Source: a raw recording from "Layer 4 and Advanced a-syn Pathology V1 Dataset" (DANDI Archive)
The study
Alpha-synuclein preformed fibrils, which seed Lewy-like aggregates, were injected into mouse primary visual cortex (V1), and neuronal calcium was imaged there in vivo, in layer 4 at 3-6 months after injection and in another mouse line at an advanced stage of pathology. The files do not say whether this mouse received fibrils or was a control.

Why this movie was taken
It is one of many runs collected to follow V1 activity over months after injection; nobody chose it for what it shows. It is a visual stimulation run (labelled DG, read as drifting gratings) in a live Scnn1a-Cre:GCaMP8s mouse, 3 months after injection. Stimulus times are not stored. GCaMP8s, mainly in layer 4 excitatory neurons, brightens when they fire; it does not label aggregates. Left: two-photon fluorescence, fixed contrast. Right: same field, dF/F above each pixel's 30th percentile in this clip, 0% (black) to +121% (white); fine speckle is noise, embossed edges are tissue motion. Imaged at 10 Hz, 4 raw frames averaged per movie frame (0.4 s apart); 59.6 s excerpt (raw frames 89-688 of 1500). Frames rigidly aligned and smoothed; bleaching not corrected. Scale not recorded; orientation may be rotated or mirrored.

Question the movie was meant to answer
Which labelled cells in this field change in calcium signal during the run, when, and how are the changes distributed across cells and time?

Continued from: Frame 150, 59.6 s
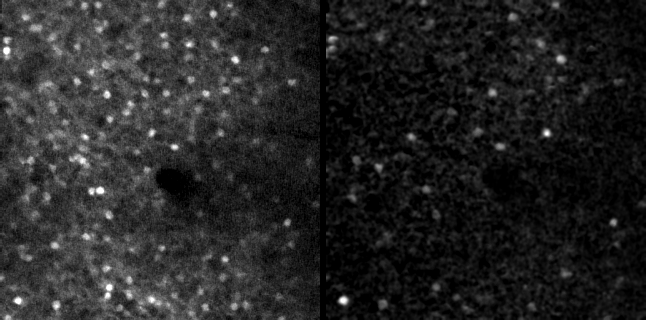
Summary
Layer 4 excitatory neurons receive thalamic input, amplify it through recurrent connections, and are restrained by inhibition. GCaMP8s reports their firing as calcium rises. Here somatic activity stayed sparse: small, changing groups of neurons brightened in staggered steps while most cells stayed near baseline. An edge neuron was active almost continuously from 8.0 to about 25 s, and a sparsely labelled-side cell gave one of the strongest responses at 21.2-23.2 s. Wider groups followed at 24.4-27.6 s, 30.0-31.2 s, 37.6-39.6 s and 50.0-51.2 s, with a local group at 45.6 s. The broadest recruitment came at 53.6-55.6 s, when several neurons probably fired repeatedly for 2 s or more before running down to 59.6 s. Beneath this, the shared neuropil signal rose and fell about every 4 s, with maxima near 14.8, 18.8, 22.4, 26.4, 30.4, 34.8, 38.4, 42.8, 50.4, 54.4 and 58.4 s. The deepest lulls fell at 12.4-13.2, 32.4-34.0, 40.4 and 48.4-48.8 s. Tuning and any effect of alpha-synuclein remain unknown.

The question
The movie answers much of this. About 90 sites, against roughly 200 resolvable somata, rise strongly at least once; a median of about 8 are well above their surroundings at a time, and at most about 30 (near 26.4 and 54.8 s). They lie on both sides of the field, though uneven labelling biases detection. Cells differ in timing, but their onsets and peaks cluster on the rising part and crest of the 4 s cycle. That period also appears in two other grating runs of this mouse, more weakly in two other mice, and not in a spontaneous run from another. A repeated grating is therefore the likeliest pacemaker, although stimulus times are not stored. The brightening scales with local labelling, so stray screen light is unlikely. Movement (14.4, 30.4, 46.0, 58.0 s) makes weak responses uncertain.

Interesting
1. The neuropil follows the 4 s cycle more regularly than most somata do. In layer 2/3, neuropil responses to gratings are also more reliable than those of nearby cells [PMC5519560]. Pooled local axons and dendrites could average over many differently tuned cells. Confidence in the rhythm is good; its stimulus origin is inferred. Align the run to a stimulus log and compare blank trials.

2. One far-edge neuron is raised near most neuropil maxima (14.8, 18.8, 22.8, 26.4, 30.8, 34.8, 50.4, 54.0, 57.6 s), while a close companion follows a different course. It may be broadly tuned or unusually excitable. Repeated recruitment is fairly sure; its cause is not. Neuropil-corrected tuning curves would decide.

3. Some somata brighten as the haze falls (27.2, 39.6, 59.6 s), and many others hold their baseline while it rises, appearing as dark discs. Individual drive may therefore separate from local network activity, through tuned input or inhibition. Confidence is moderate, because small focus shifts occur. A static red marker would control for movement, and recording inhibitory neurons would test the mechanism.

